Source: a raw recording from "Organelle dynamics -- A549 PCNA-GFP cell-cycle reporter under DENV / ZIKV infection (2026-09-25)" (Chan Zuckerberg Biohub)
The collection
Live A549 human lung adenocarcinoma cells, endogenously tagged with PCNA-GFP, were left uninfected (well C2) or infected at MOI 5 with dengue virus (C3) or Zika virus (C4), 33 fields per condition, and imaged in 3D on the mantis correlative label-free and light-sheet microscope. It records organelle and cell-cycle dynamics during infection.

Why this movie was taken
It is one field of the dengue well, not chosen for what it shows, so it may be uneventful. Left panel: PCNA-GFP fluorescence (white), a reporter of DNA replication foci in S phase. Right panel: label-free phase of the same field, one plane. No channel reports which cells are infected. 91 frames, 30 min apart, from 3 h to 48 h after infection; virus was added before the first frame. 0.227 µm per pixel. Fluorescence is a projection that may not span the cells' whole depth, shown with gamma 0.55 and fixed contrast; the brightest parts can saturate. Bleaching, drift and focus are uncorrected. Fields of one well can overlap and are not independent replicates.

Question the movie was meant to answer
How do PCNA signal, cell-cycle behaviour and cell appearance in this field behave between 3 and 48 h after dengue virus was added, and do they change?

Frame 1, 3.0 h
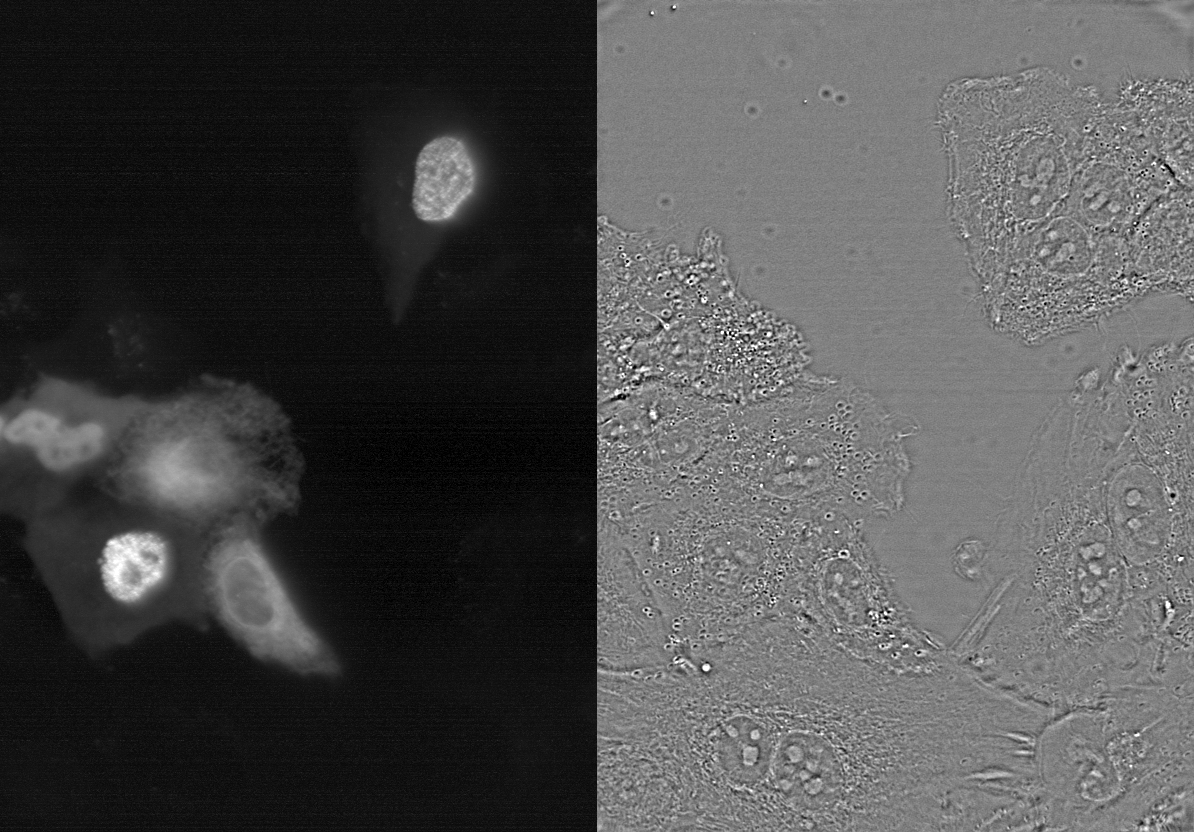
These A549 lung epithelial cells carry a GFP tag on PCNA, the sliding clamp that holds DNA polymerases on their template. PCNA is normally spread through the nucleoplasm in G1 and G2, and gathers into replication foci in S phase. Dengue virus is an RNA virus that copies itself on remodelled ER membranes, so the movie asks whether a cytoplasmic infection alters host DNA replication, division or survival.

At 3 h, entry and first translation are probably under way, but nothing here identifies an infected cell. The cells are spread in islands beside open substrate, with intact nuclei, prominent nucleoli and no rounded mitotic cells. Two nuclei look to be in S phase: one has fine, widespread PCNA texture, and the other has brighter, coarser texture around dark nucleoli. Two adjoining nuclear profiles at the left edge, possibly one binucleate cell, hold smoother PCNA, consistent with G1 or G2.

Two neighbouring cells differ: their signal is mostly cytoplasmic, reticular in one and rimming the nucleus in the other. This resembles ER more than normal PCNA, perhaps from a mistagged or different reporter, and at 3 h it cannot be credited to virus. Most other cells show little or no GFP, so only a few can report cell-cycle phase. Many cells contain round, refractile granules, probably lipid droplets or vesicles.

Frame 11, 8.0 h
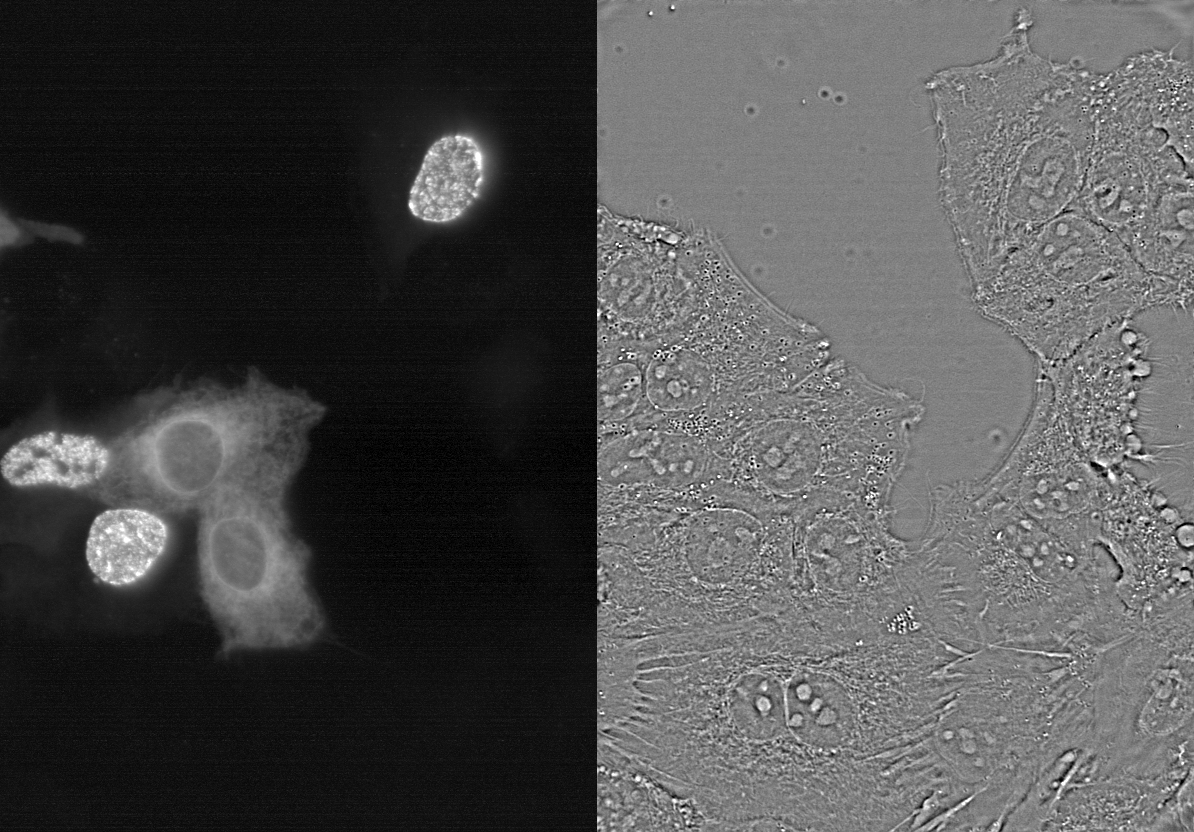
The cell at the left edge has entered S phase. Its PCNA stays smooth, apart from dark nucleolar gaps, until 6.5 h, then breaks into many bright foci by 7.0 h as its cytoplasmic GFP falls. Clamps are probably being loaded at newly fired origins while the free pool moves into the nucleus. That makes the earlier smooth state G1, not G2, and the paired profiles now look more like one lobed nucleus.

The two nuclei already in S phase keep replicating. The isolated one gains brighter foci along its rim, and its neighbour's signal fills in around the nucleoli, consistent with progress toward mid-S, when peripheral and perinucleolar chromatin replicates. Any infection has not visibly blocked S-phase entry here.

Unlabelled cells divide as well. One beside the gap loses its nuclear outline by 5.5 h, rounds on retraction fibres at 6.0 h and is two bodies by 6.5 h. A second, at the right margin, contracts on retraction fibres at 7.5 h and splits by 8.0 h. Its two halves carry rounded blebs along their outer edges, as often seen during cytokinesis and early respreading. Infection of either is unknown.

The two ER-like cells keep nuclear rims and dim nuclear interiors, so their pattern is persistent, and cells spread across the gap.

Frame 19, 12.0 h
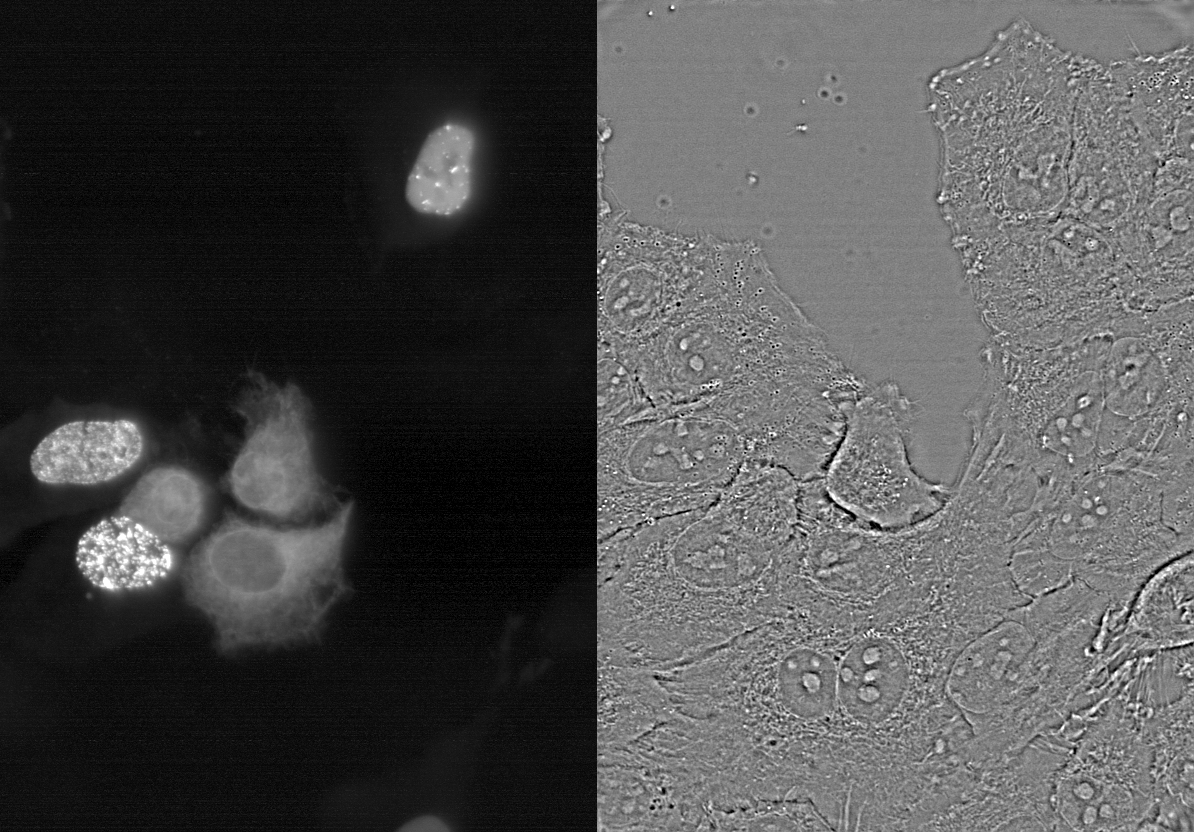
One of the two ER-like cells divides, the first GFP-positive cell here to be seen doing so. It is still flat with a nuclear rim at 10.5 h. By 11.5 h it has contracted, the rim is lost and an irregular dark centre remains, probably condensed chromosomes excluding the GFP. By 12 h two daughters have separated, each with a rounded nucleus. Its unusual GFP pattern therefore marks a cycling cell, although its infection status is unknown.

The isolated nucleus passes through late S phase. Its PCNA gathers into fewer, coarser foci by 10 h, then becomes mostly diffuse from 10.5 h as clamps unload. The few bright spots at 12 h are probably the last heterochromatin replicating, with S phase not quite finished. The lower S-phase neighbour's foci coarsen, consistent with mid-to-late S, while the left nucleus remains finely speckled, earlier in the programme.

The two halves of the cell that split at the right margin lose their blebs and have nuclei with nucleoli by 9.0–9.5 h, so they are viable daughters and the blebbing belonged to division.

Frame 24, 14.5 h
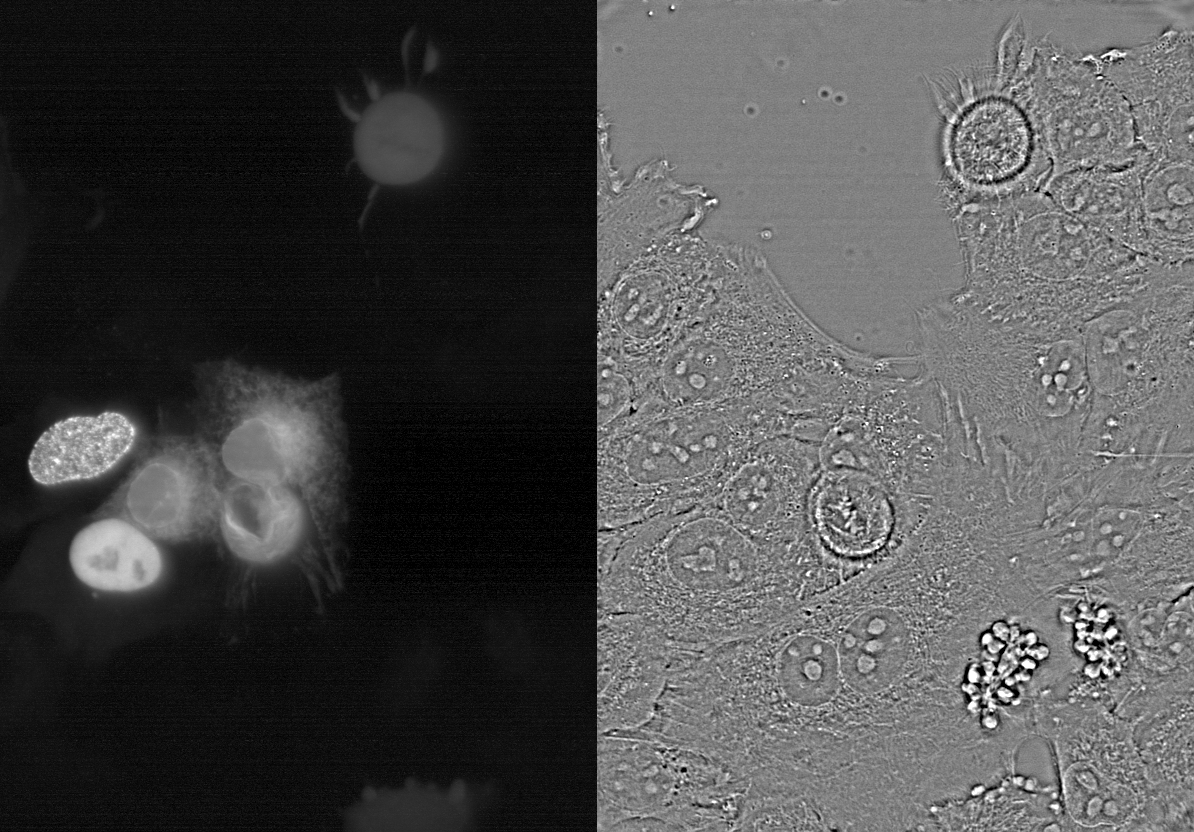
The isolated cell has gone from the end of S phase into mitosis. Its last PCNA foci nearly vanish by 12.5 h, and its smooth nucleus at 13.0–14.0 h reports a short G2. By 14.5 h it is a sphere on retraction fibres with dim PCNA throughout, so the nuclear envelope has broken down. Its lower-left counterpart finishes S phase too: coarse foci dwindle at 13.5 h and disperse by 14.0–14.5 h, consistent with G2. The left nucleus is still replicating.

Mitosis is widespread. A PCNA-positive cell at the lower margin has a smooth nucleus until 13.5 h, then is rounded with dim PCNA at 14.0 h and blebbing at 14.5 h. The second ER-like cell rounds by 14.5 h with GFP-bearing membranes around a dark chromosome region, while the first one's daughters have respread and regained nuclear rims. An unlabelled cell in the right island rounds on retraction fibres at 13.0 h and is flat again by 13.5 h, probably after dividing. The dengue well thus still supports cycling, though no cell is known to be infected.

An unlabelled cell near the lower right collapses between 13.5 and 14.0 h into blebs, which form two clusters by 14.5 h. Apoptosis is likely, but violently blebbing daughters remain possible.

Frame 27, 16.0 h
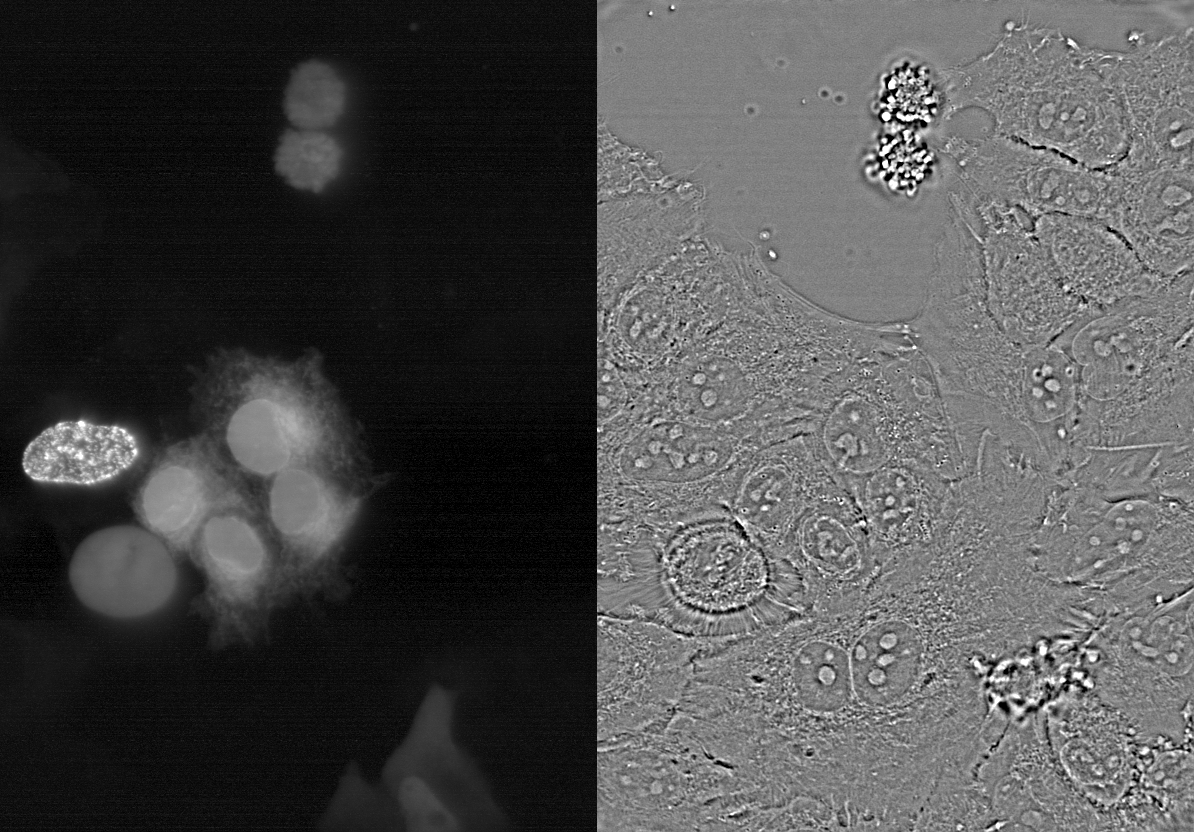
Mitosis continues in several cells, so the dengue well still supports division at 16 h, although no cell's infection status is known. The lower-margin PCNA cell has become two daughters by 15.0 h, one already showing a re-formed, PCNA-bearing nucleus, so import recovers within about half an hour of cytokinesis. The second ER-like cell splits by 15.0 h, and its daughters regain nuclear rims and respread, leaving four descendants of the original two.

The lower-left cell stays in G2 until 15.5 h, then rounds on retraction fibres. Its PCNA now fills the whole cell, showing nuclear envelope breakdown, and a faint dark band probably marks chromosomes at metaphase. An unlabelled cell in the right island shows a plate-like line at 15.5 h and appears divided by 16.0 h.

The isolated mitotic cell becomes two similar, strongly blebbing bodies, each retaining diffuse PCNA. Division with cortical blebbing is likely, but death during or after mitosis remains possible. The lower-right clusters merge into one dense mass with thin processes and do not respread, so death remains the likelier reading there.

The left nucleus remains in S phase, nine hours after entry, with coarser and more peripheral foci consistent with mid-S.

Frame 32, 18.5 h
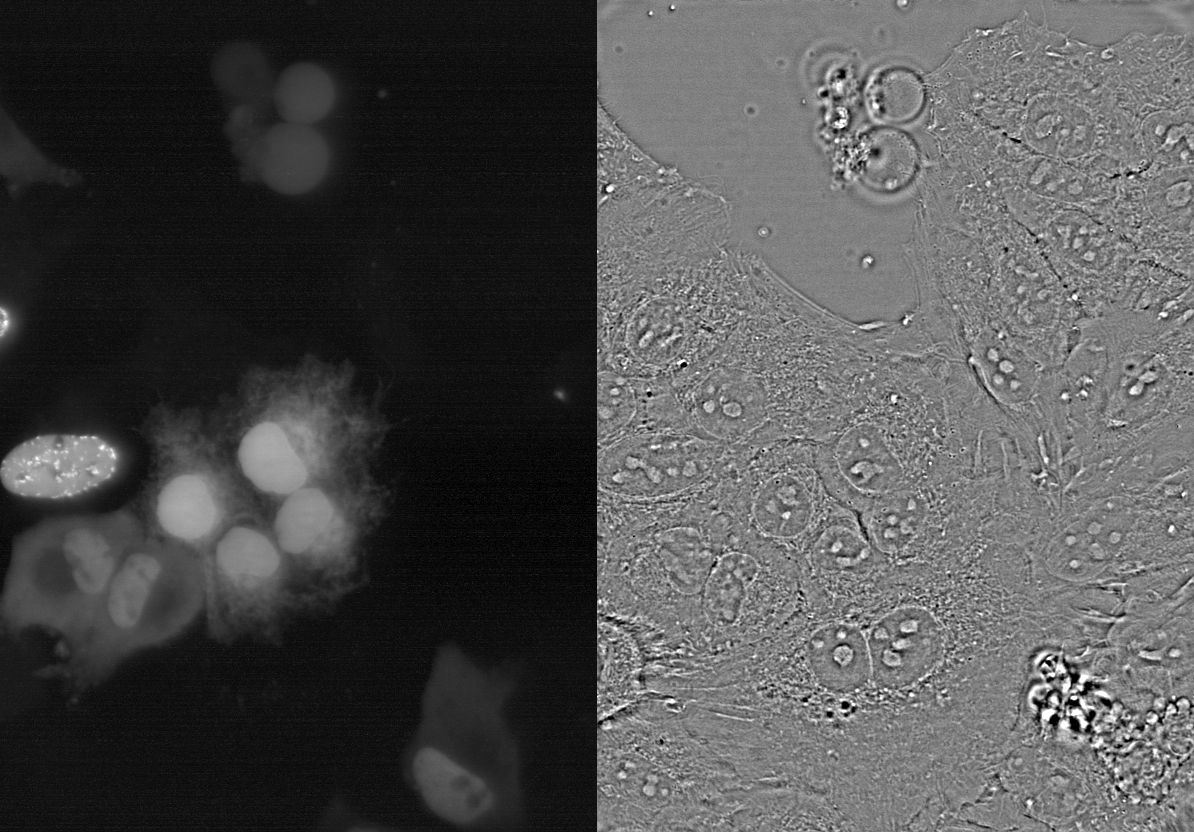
Cells in this field now have sharply different fates after mitosis. The lower-left cell divides by 16.5 h, and its daughters rebuild nuclei by 17.0 h, regaining nuclear PCNA with nucleolar gaps and respreading, consistent with early G1. The isolated pair instead blebs until 17.0 h, smooths into two spheres by 17.5 h, then balloons by 18.0 h beside shed vesicles while PCNA dims. This favours death after mitosis, with late membrane failure and leakage. An unlabelled lower-right cell is a sphere at 17.0 h and splits into blebbing bodies by 17.5 h, but these are flattening into granular cytoplasm by 18.5 h, so a blebbing division fits better than death. Dengue or mitotic stress could contribute to the deaths; neither is shown.

The left nucleus reaches late S. Its foci coarsen until 17.5 h, then dwindle as diffuse PCNA rises, consistent with clamp unloading.

The four ER-like descendants fill their nuclei with GFP. In one lineage the nuclear-to-cytoplasmic ratio rises from about 0.7 at 9–11 h to 1.4 at 16 h and 2.4 at 18.5 h. Projected envelope signal would not exceed the cytoplasm this way, so GFP is probably being imported, as if released from a membrane anchor.

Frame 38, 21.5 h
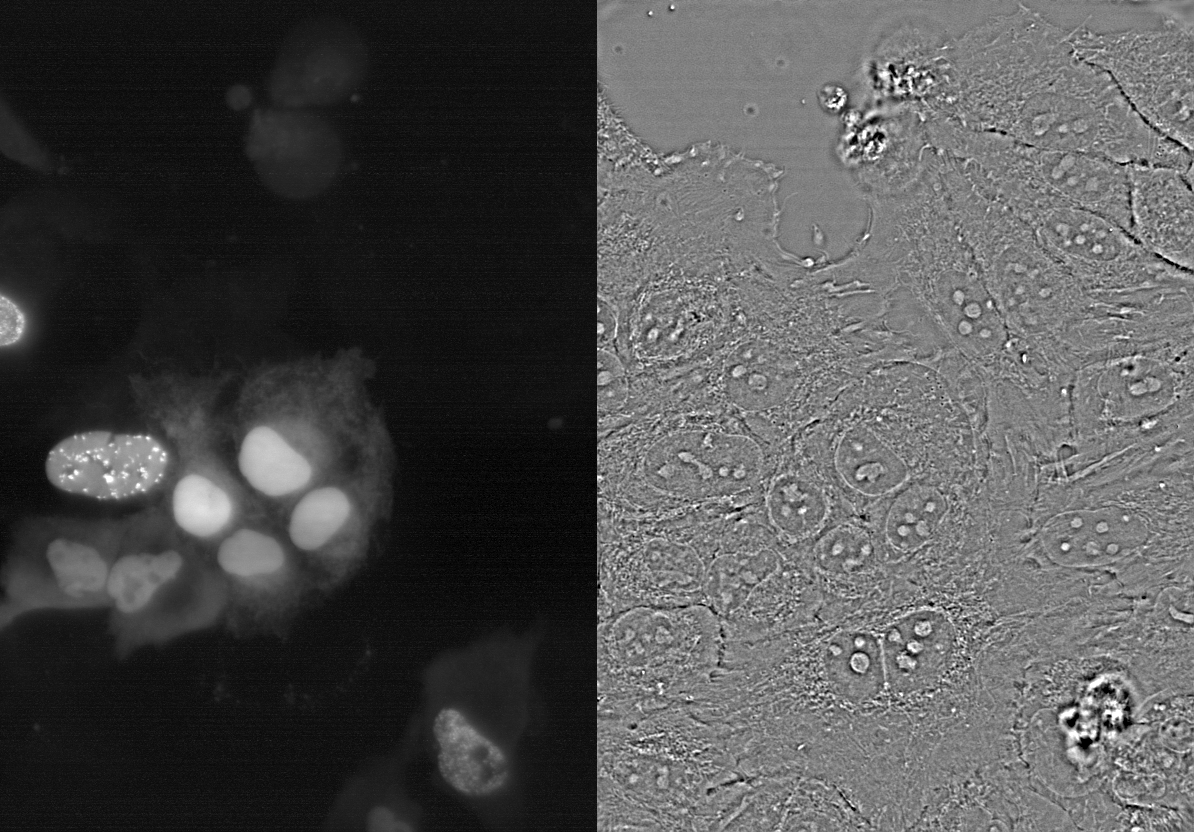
A second observed cell crosses from G1 into S phase. The PCNA-positive daughter near the lower margin, born at about 14.5–15 h, keeps smooth nuclear signal at 19.0 h. By 19.5 h its nucleus is studded with foci and about half again as bright, and it stays mottled as cytoplasmic GFP dims, consistent with clamp loading at firing origins. Origin licensing and firing therefore still work in this cell, about 5 h after its birth, though its infection status is unknown.

The left nucleus is still in late S, with fewer, coarser, brighter foci at 21.5 h. Foci have persisted for 14.5 h. That is not abnormally long here: tracked uninfected cells imaged the same way also keep foci for about 15 h or more, so the duration gives no sign of replication stress.

The lower-left daughters stay smooth with nucleolar gaps, consistent with G1. The four ER-like descendants keep smooth nuclear GFP without foci or clear nucleolar gaps, so their phase is uncertain.

The post-mitotic pair swells into faint ghosts around granular remnants, supporting membrane failure and death. Neighbouring cells spread into the gap.

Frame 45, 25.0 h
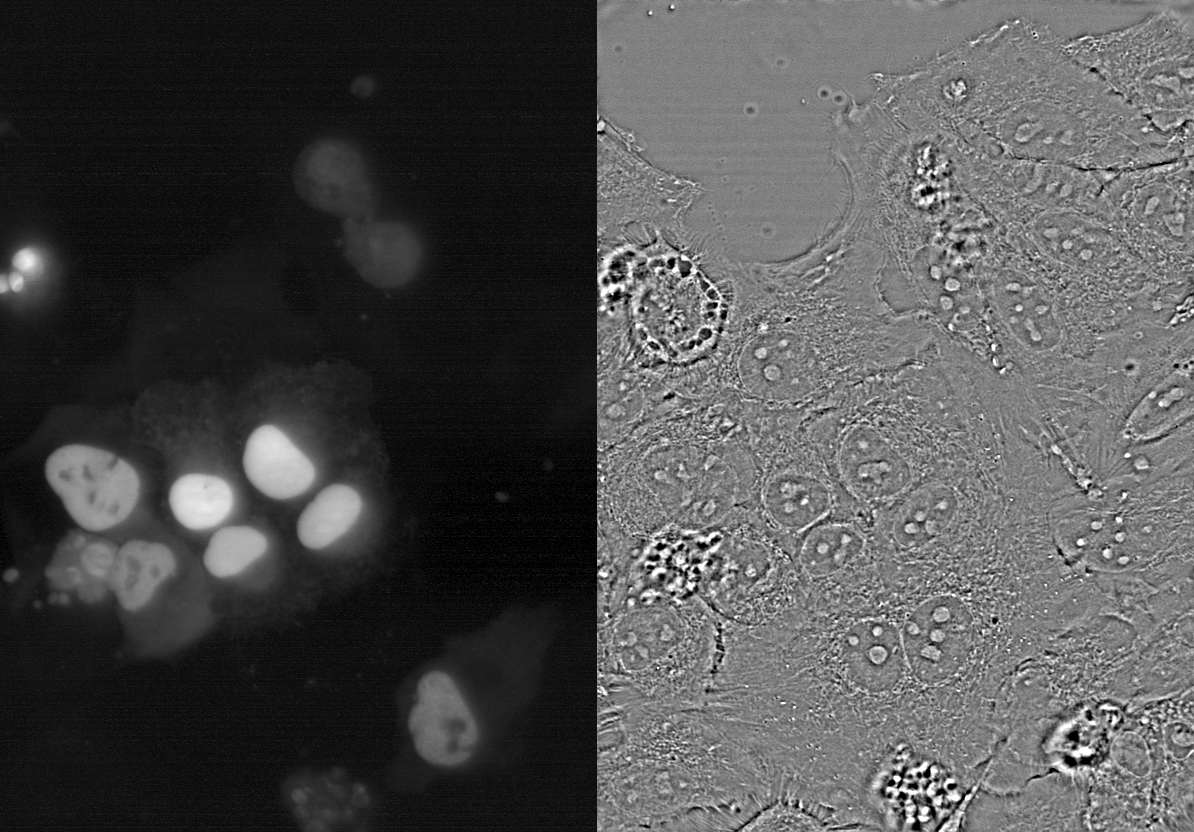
Death now becomes more frequent in this field. One of the two G1 daughters at lower left blebs apart by 24.0 h, about 7.5 h after birth, and its PCNA breaks into round bodies. Its sister keeps an intact nucleus with nucleolar gaps. A focus-bearing nucleus at the left edge gives way to bright compact bodies beside a blebbing cell. The dim cell at the lower margin, sister of the lower-right cell, fragments between 23.0 and 24.0 h, about 8.5 h after birth. Apoptosis is likely in these cells. Dengue cytopathology, interferon signalling or phototoxicity could contribute, but infection remains unmarked.

The left replicating nucleus leaves S phase: its foci nearly vanish by 22.0 h and smooth PCNA persists from 22.5 h, indicating G2 after roughly 15 h of replication.

The lower-right nucleus loses its foci by 24.0–25.0 h, only 4.5–5.5 h after S-phase entry, while its outline stays as sharp as before, so defocus does not explain it. Tracked uninfected nuclei keep foci throughout S phase, so replication here may have stalled or paused.

The ER-like descendants' nuclei brighten as cytoplasmic GFP dims, consistent with continued nuclear import, still without foci.

